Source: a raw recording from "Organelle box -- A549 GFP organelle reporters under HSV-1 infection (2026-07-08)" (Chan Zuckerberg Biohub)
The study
Live human A549 lung adenocarcinoma cells, each well carrying one GFP-tagged organelle marker, are left uninfected or given mCherry-tagged herpes simplex virus 1 (HSV-1) at MOI 3, and imaged on a spinning-disk confocal.

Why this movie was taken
It is one of 32 infected fields (wells B3, C3) with this marker; 18 uninfected fields (wells A3, D3) are the controls. Nobody chose it for what it shows. One field is shown in four panels: top left, GFP-TOMM70 (mitochondrial outer membrane), a maximum projection that may not span the cells' whole depth; top right, label-free phase, one plane; bottom left, the virus's mCherry, which fills infected cells, one plane; bottom right, Hoechst (DNA), one plane. There are only 7 frames, at 0, 3, 6, 9, 12, 15 and 18 h after virus was added; cells can move, divide or detach unseen between them. Scale 0.351 µm per pixel. Fluorescence is shown at fixed contrast with gamma 0.7, and the brightest parts can saturate. Bleaching, drift and focus are not corrected. Fields of one well may overlap and are not independent replicates.

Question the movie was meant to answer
Do the mitochondria, nuclei, cell shape and viral mCherry signal change over 18 h after virus is added, and if so when and in which cells?

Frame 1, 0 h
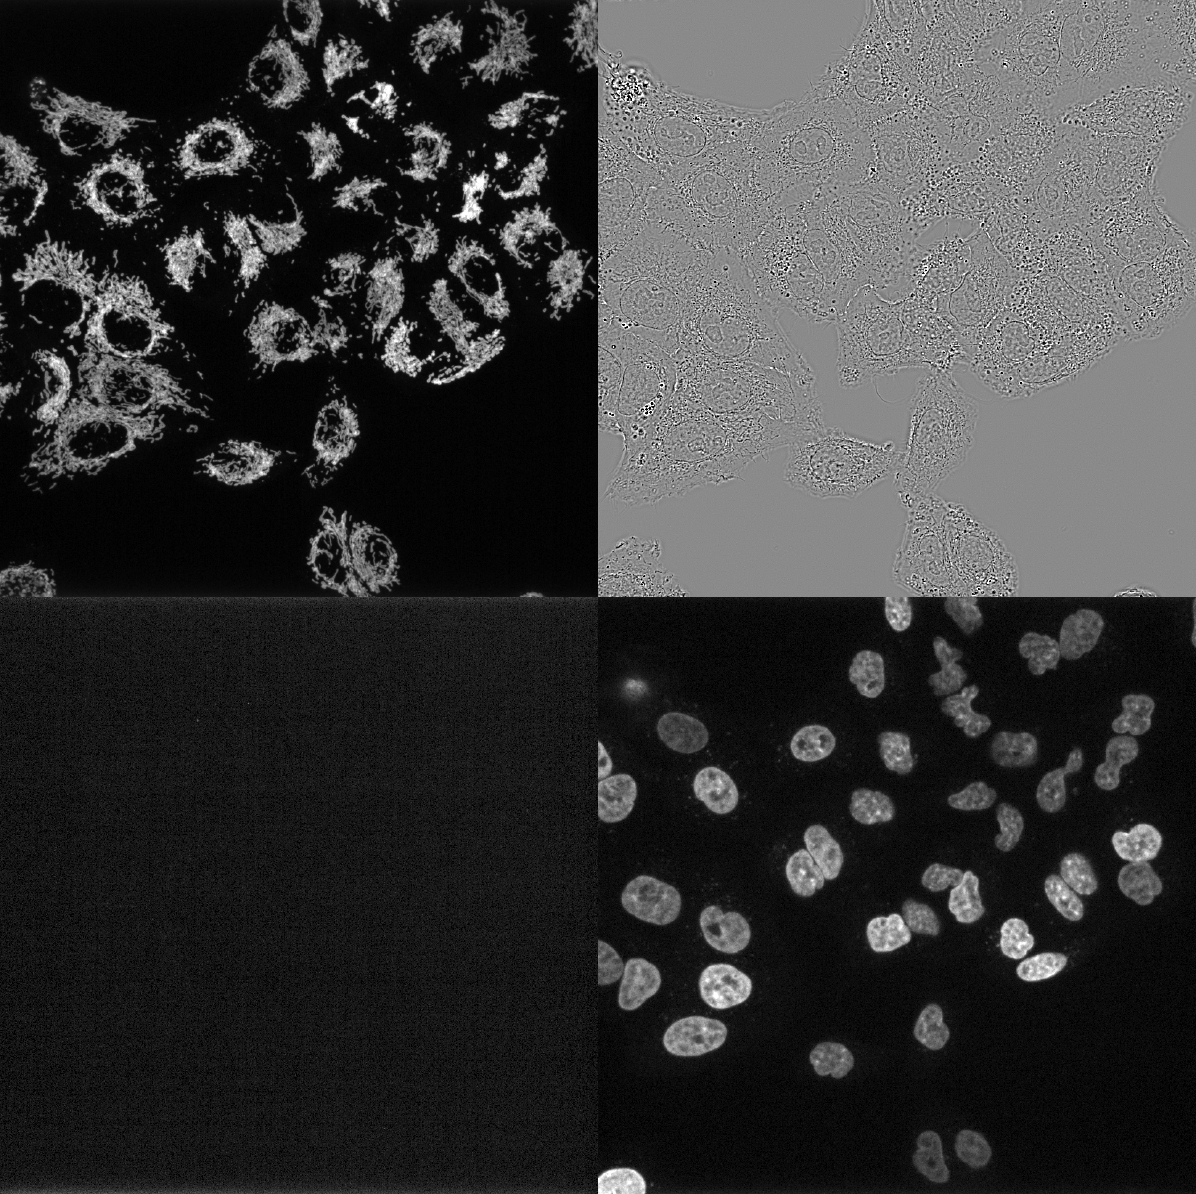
These A549 cells are a flat, epithelial-like lung cancer line whose mitochondria normally form tubules that fuse, divide and travel along microtubules. GFP-TOMM70 marks the outer membrane, where TOMM70 receives proteins for import; in other work it also links MAVS to antiviral signalling. HSV-1 must enter, send its capsid to a nuclear pore and release its DNA before viral genes are expressed and replication compartments reorganise the nucleus. The mCherry signal should therefore report established viral expression rather than entry, and comparing cells over time tests whether mitochondria and shape change with it.

At 0 h no cell shows mCherry above background, as expected before viral genes have been expressed; this does not tell us which cells have met virus. The cells are well spread in a cohesive island with open space around it. Most hold threadlike mitochondria around the nucleus, thinning toward the periphery, while a few in the crowded part of the island already have dense, bright clumps. Nuclei have textured chromatin and dark areas, probably nucleoli, and many there are lobed or pinched. Such clumps and odd nuclei are thus baseline variation and cannot later be credited to infection by themselves. One granular, rounded body at the island's edge, with blurred Hoechst, is probably a dying or detached cell.

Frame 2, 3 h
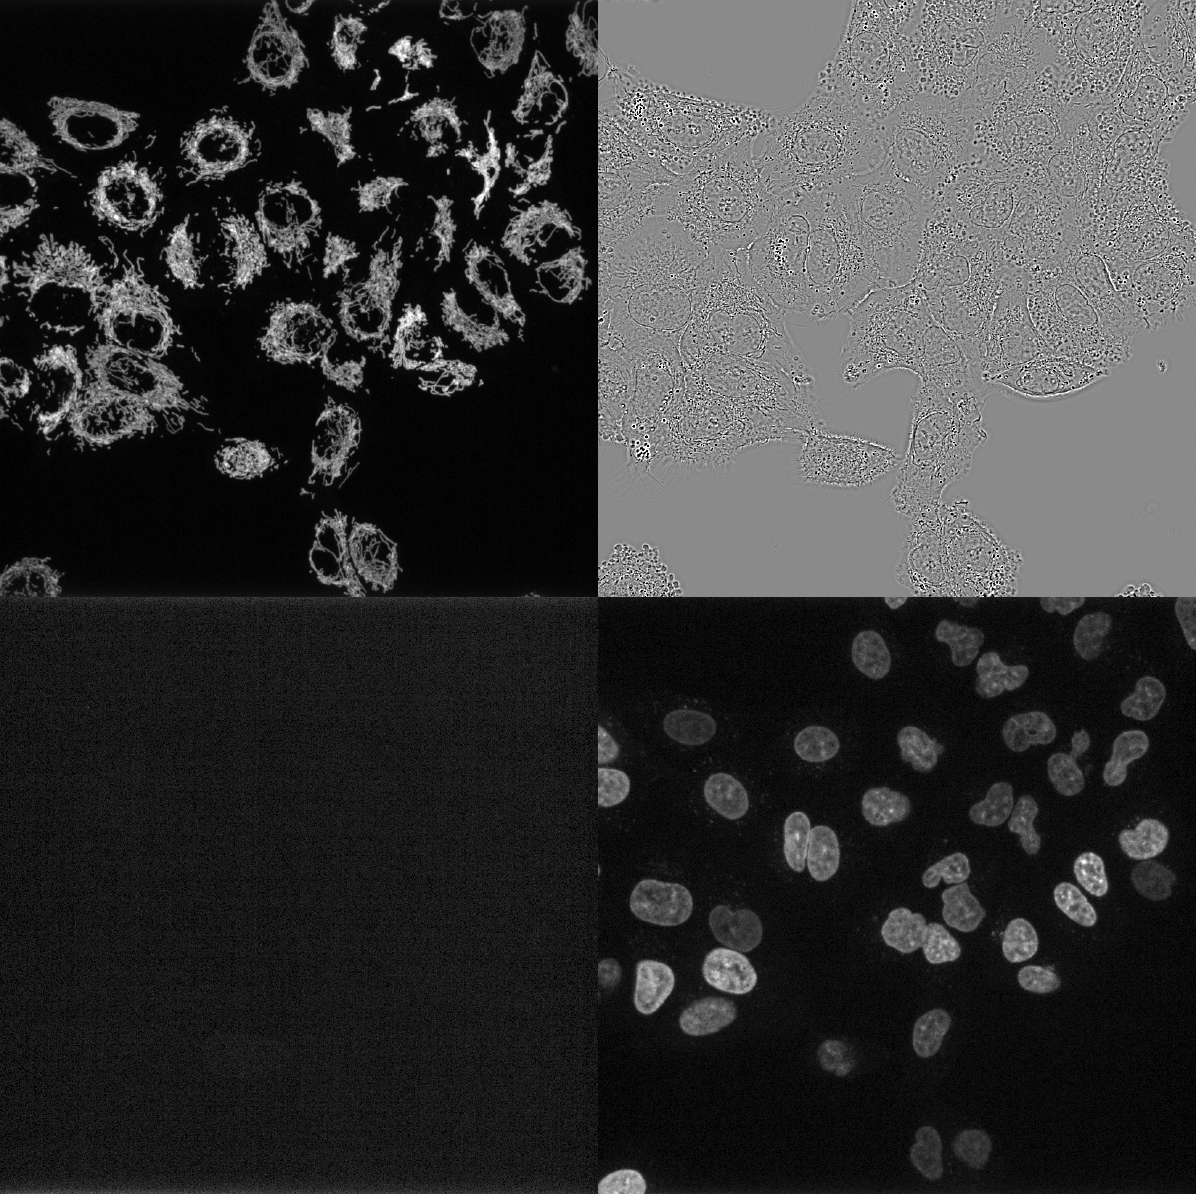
The cells are in the window when HSV-1 is entering and starting its first genes, and one of them has probably already begun: a cell at the island's lower edge is just visible in mCherry, barely above background. No other cell can yet be called infected. The mitochondrial networks stay tubular: in many cells TOMM70 threads are gathered in a clearer ring around the nucleus with fewer scattered pieces outside, while the dense clumps persist in crowded cells.

Many nuclei look smoother, and several lose their obvious dark nucleolar areas although their outlines stay sharp. Early viral reorganisation of chromatin could do this, but a small shift of the imaging plane could too. They are also dimmer, but uninfected nuclei lose about a quarter to a third of their Hoechst signal over the same interval, so much of the dimming is not viral. Some pinched nuclei persist.

The faintly mCherry-positive cell has become more compact, with mitochondria packed closely and a smaller, blurred nucleus, so its shape change may belong to early infection. A separate cell below the island now has rounded, bleb-like margins, which may be stress, infection or an ordinary shape change. The blurred nucleus of the presumed dying body is gone and only a granular patch remains, so it has probably broken up or detached.

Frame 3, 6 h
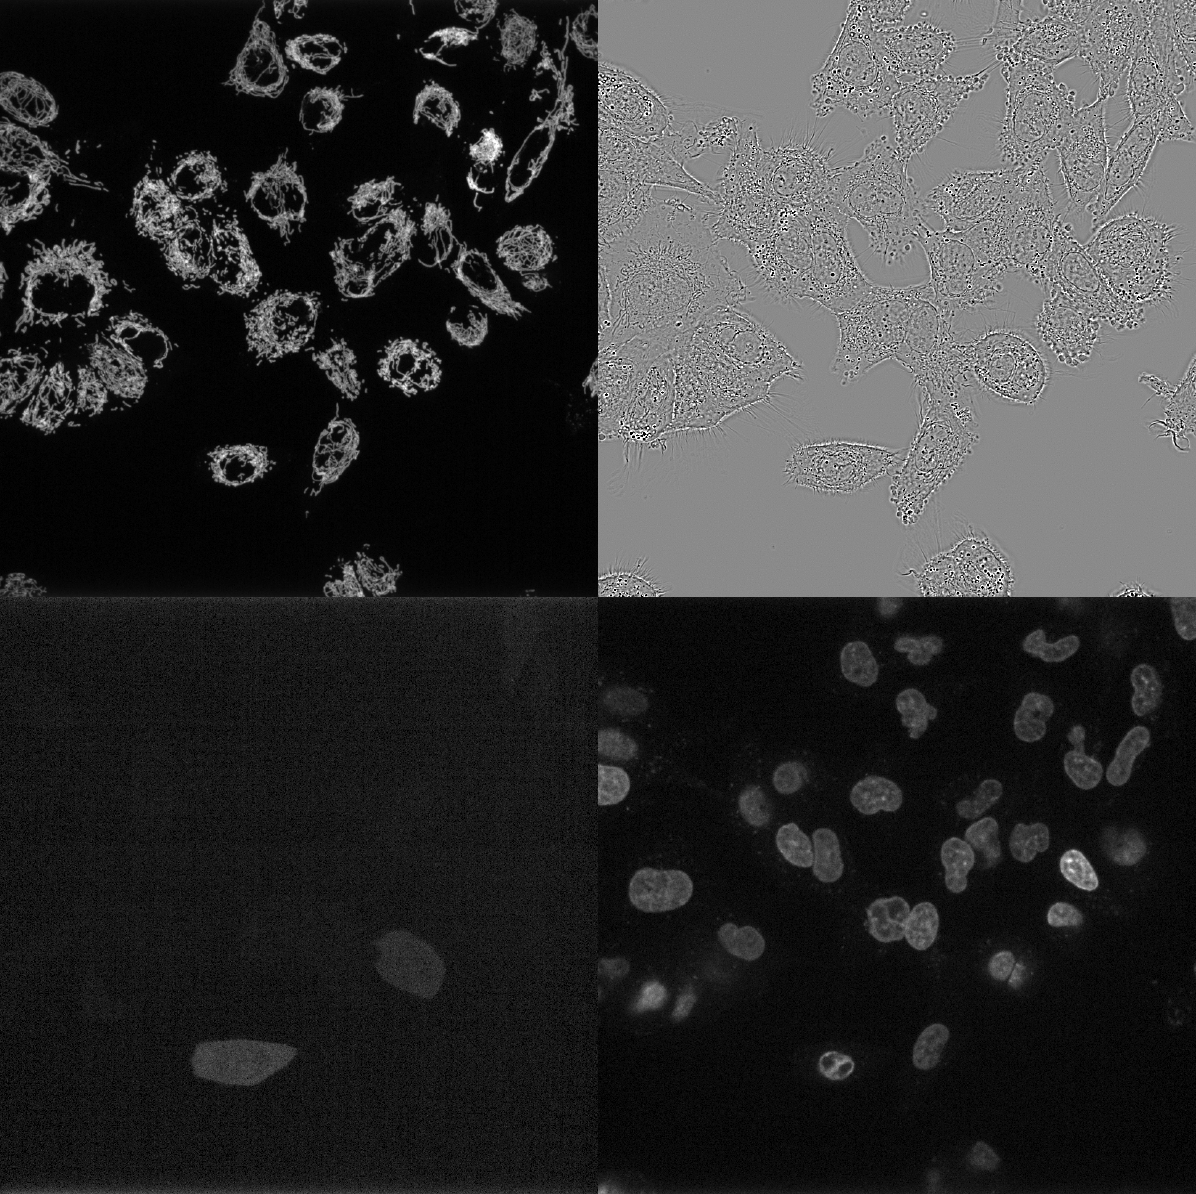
Two cells have now clearly established viral gene expression, as mCherry fills them above background, and a few others, including one in the upper-right group and one in the left-hand group, are only just detectable. The brightest is the compact cell at the island's lower edge that was barely visible at 3 h. Its Hoechst now forms a sharp rim and septum around dark spaces, which fits viral replication compartments pushing chromatin aside, though Hoechst cannot identify them. Its mitochondria have gone from a dense mat over the nucleus to a perinuclear ring of mostly short tubules. The dimmer cell, at the island's right margin, has a similar ring of short pieces; its single mCherry profile covers two closely pressed nuclei, so it is either binucleate or two overlapping cells.

The mCherry-negative cells have also changed: gaps open through the island, edges retract on fine fibres and bleb, and some central mitochondria look shorter. Cell cover falls by about a tenth in these three hours and also falls in other infected fields, whereas uninfected islands keep spreading, so retraction goes with exposure to virus even where mCherry is not yet detectable. Those cells may carry infection below detection or respond to infected neighbours. Blurred nuclei at the left probably sit in thickened cells, outside the plane.

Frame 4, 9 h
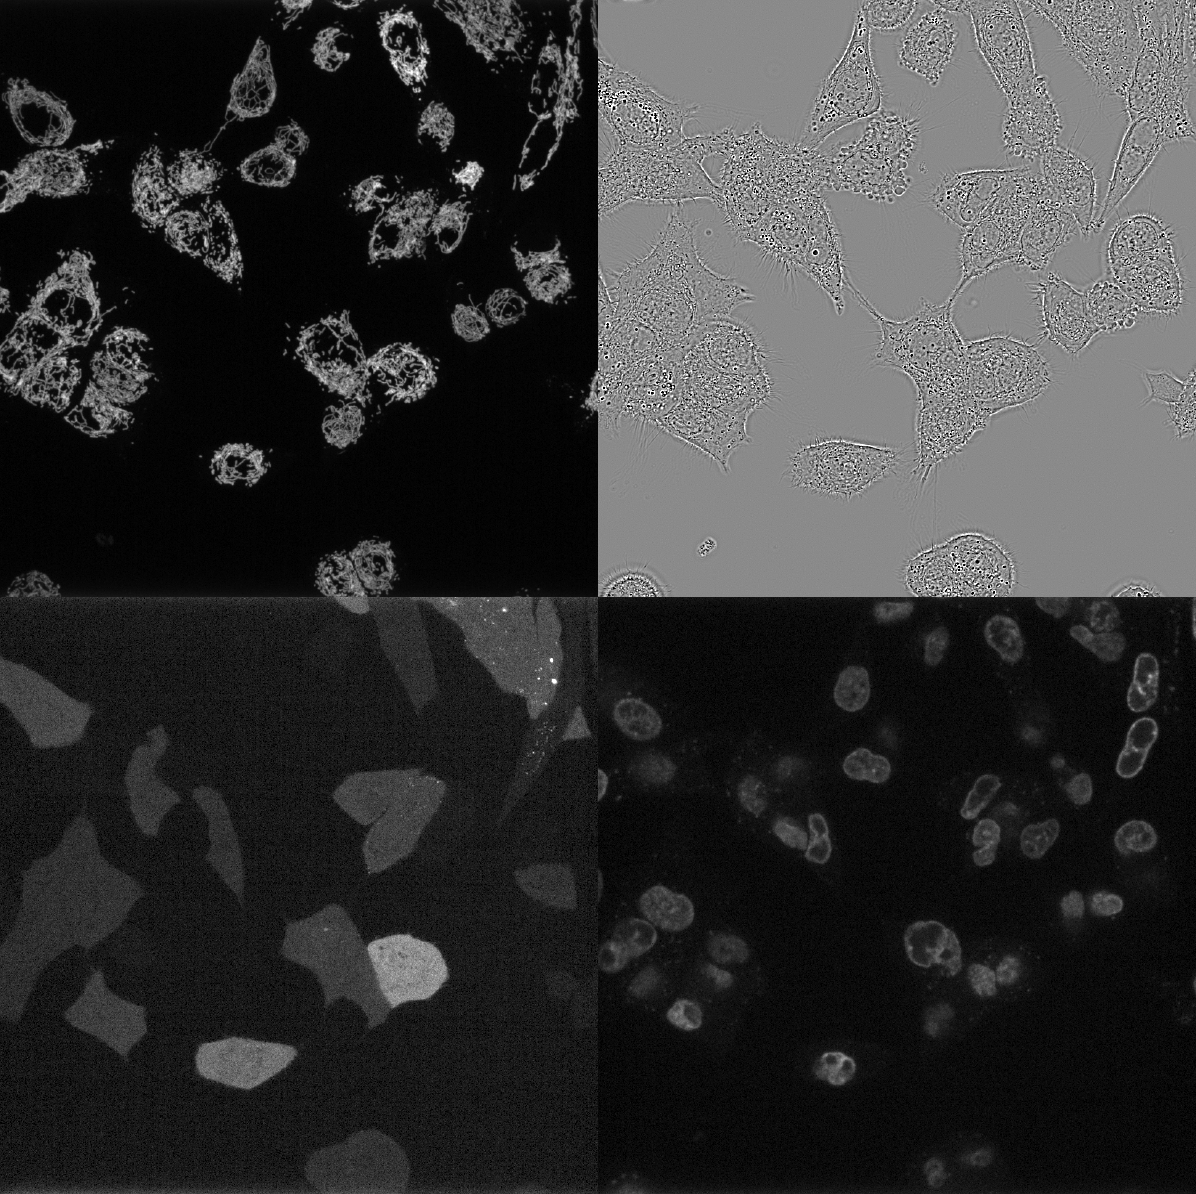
Many more cells have crossed into detectable viral expression: about seventeen now show mCherry, and the two that led at 6 h remain the brightest, with the right-margin cell overtaking the lower-edge one. At MOI 3 this staggering probably reflects differing virus doses and nuclear events more than spread, though spread cannot be excluded; in other work the start of HSV-1 reporter expression varied by more than 3 h between cells even at MOI 5 (PMC5671993).

Nuclei are remodelling too. The lower-edge nucleus has several dark spaces, and more nuclei in mCherry-positive cells now have a thin Hoechst rim around a cleared interior, as expected if replication compartments push chromatin outward. One elongated nucleus at the upper right shows this in a spindle cell where mCherry is still faint, so mCherry brightness is not a strict clock of nuclear change.

Mitochondria change less uniformly. Some positive cells hold short pieces, others keep tubules, and several negative cells retain long, thin threads, so the link to infection is loose. A heavily blebbing pair of cells is mCherry-negative, yet one of its nuclei is already rimmed and paler inside, so it may be infected but below detection. The island has broken into smaller groups containing both kinds of cell. Uninfected islands do not break up over these hours, so this is probably an effect of the infection on the culture rather than ordinary stress.

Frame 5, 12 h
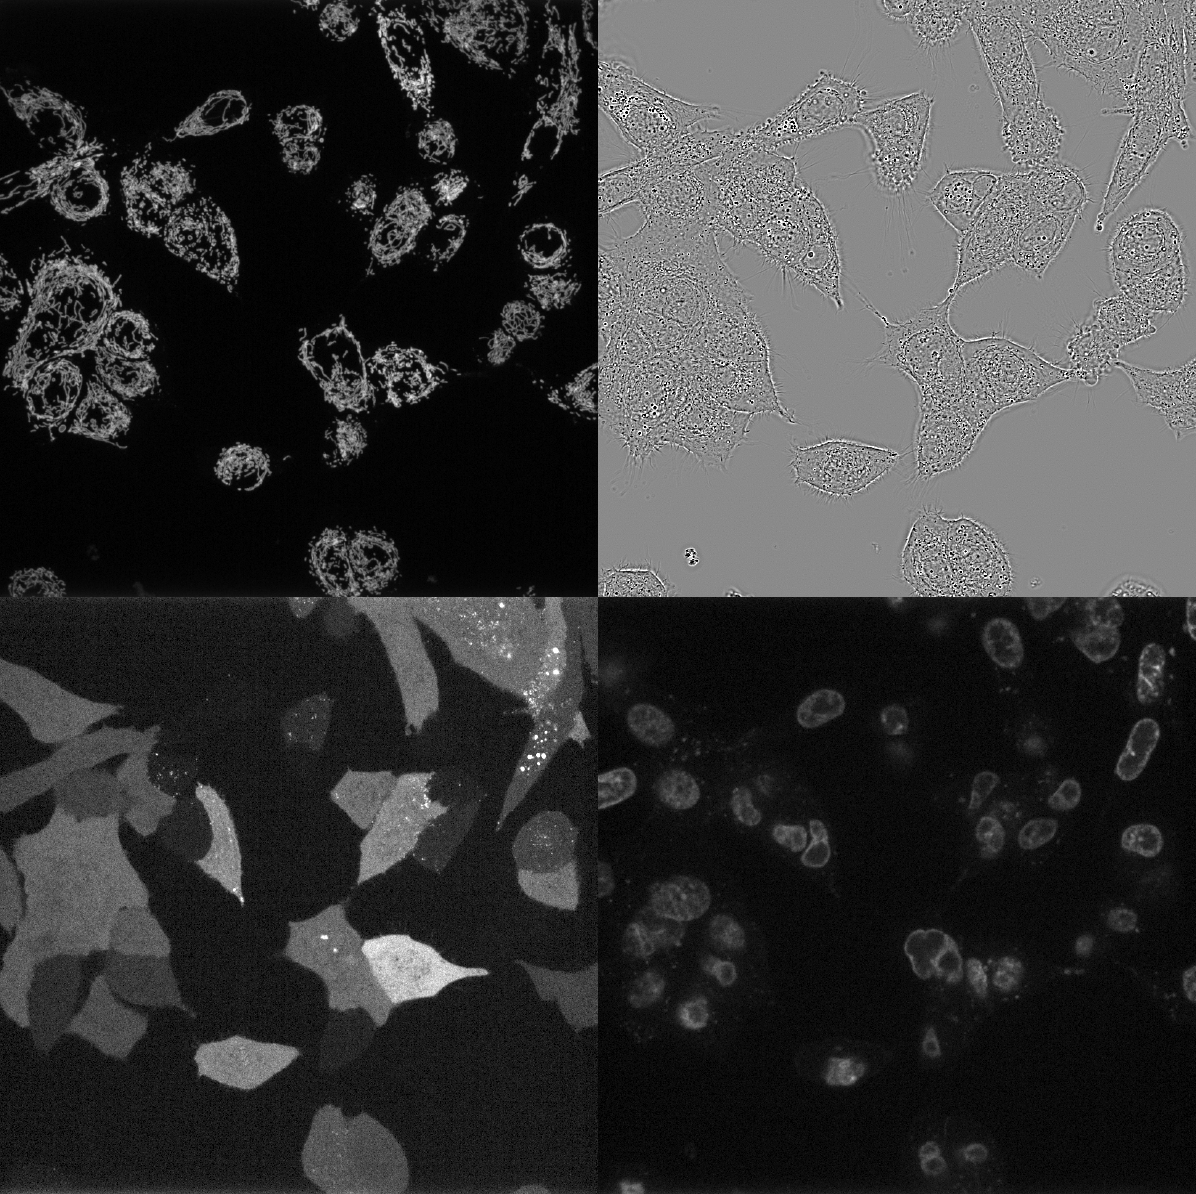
Viral expression is now established in most cells: those positive at 9 h hold more mCherry, and faint signal appears in many neighbours. Late-starting cells from the first inoculum could explain this, but infection by new progeny is now plausible too. One spread cell near the top of the island is still barely above mCherry background, yet its nucleus already has a thin Hoechst rim and cleared interior, so nuclear remodelling can run ahead of detectable mCherry. Bright mCherry granules have multiplied, most in the upper-right cells; they may be protein held in lysosomes or aggregates, and cannot be called virions.

The blebbing pair has partly respread. One of its cells has smoother edges and now shows faint mCherry with granules, while the other still blebs and is close to background, so the blebbing was probably reversible and preceded detectable expression rather than death. The left-hand cells have also flattened into a more continuous sheet, and the largest mCherry profile there evenly covers more than one nucleus.

Mitochondria still do not simply fragment: positive cells there hold long tubules curving around their nuclei, while the lower-edge cell has gathered its mitochondria into a compact mass even as its mCherry rises by about a third. Its nucleus has lost its sharp septa, through further remodelling or defocus; the central nucleus keeps its rimmed, cleared spaces.

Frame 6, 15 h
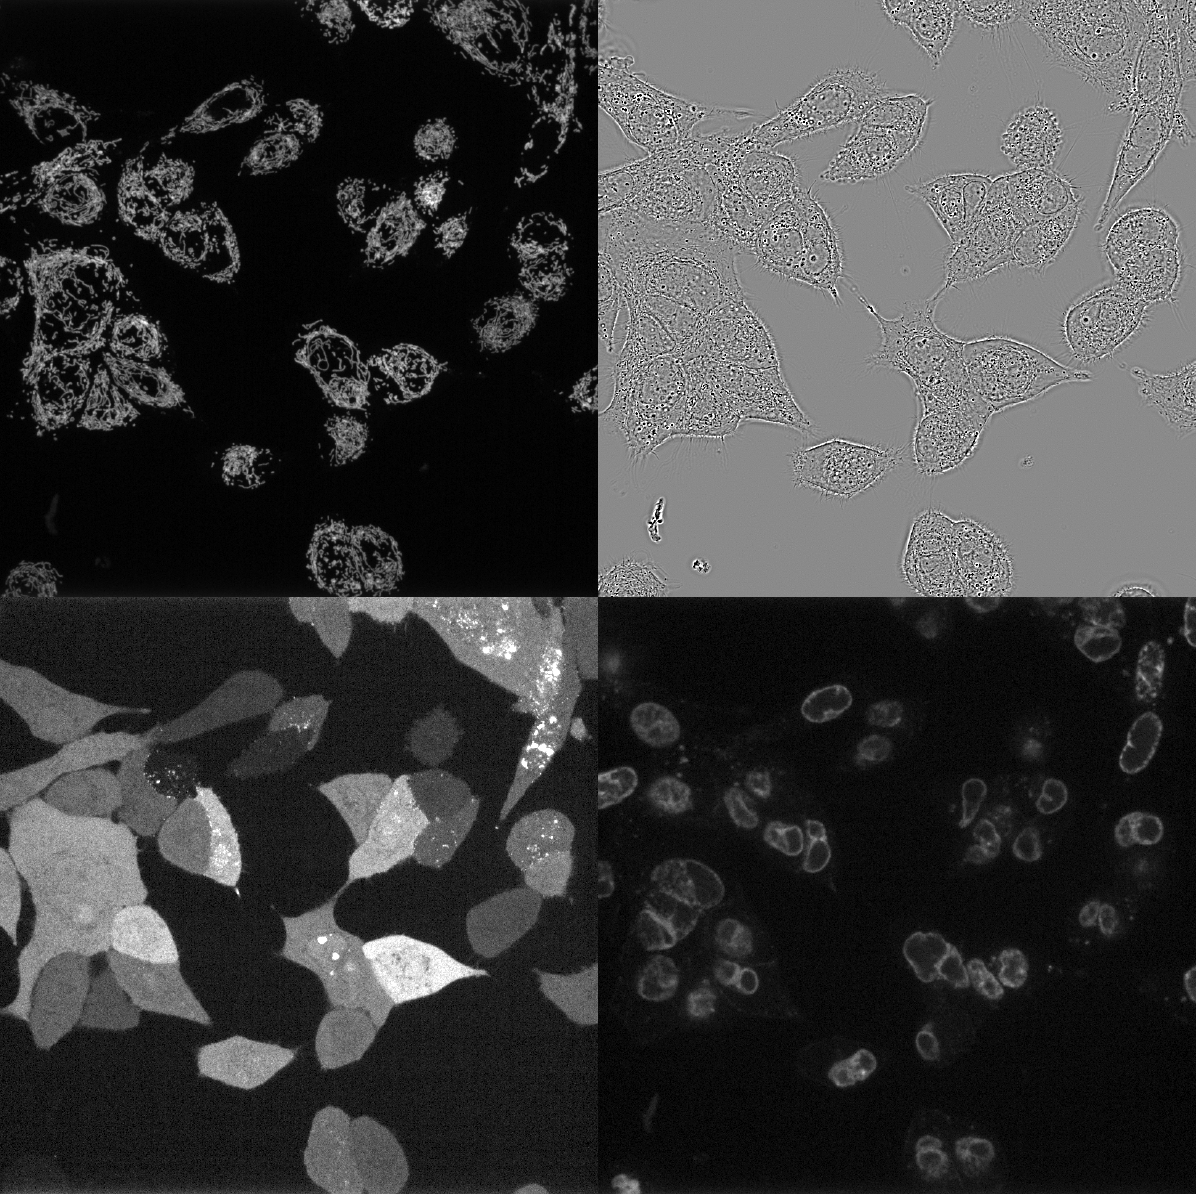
Nearly every cell now expresses detectable viral protein, and late starters rise quickly: the dim partner of a bright granular cell at the right edge of the left-hand group, and the cell below the central group, each gain eight- to ninefold in three hours. One cell in the left-hand sheet triples from moderate to among the brightest, while the first expresser gains only about a fifth. The spread cell near the top that was barely above background has turned faintly positive, as has a right-hand cell that was blebbing and near background at 12 h and is now smooth-edged. One neighbour of the left sheet still has mCherry granules but only a weak diffuse signal, so its granules may be material taken up from outside.

Nuclear clearing has spread, with thin Hoechst rims and septa in many cells, including faint ones, which supports growing replication compartments. The lower-edge nucleus shows sharp septa again, so their loss at 12 h was probably defocus.

That cell's mitochondria are now clumped at one side of the nucleus with short pieces scattered around, while left-sheet cells keep long tubules despite expression. Several cells have become compact with smoother margins, but there is no widespread detachment or lysis.

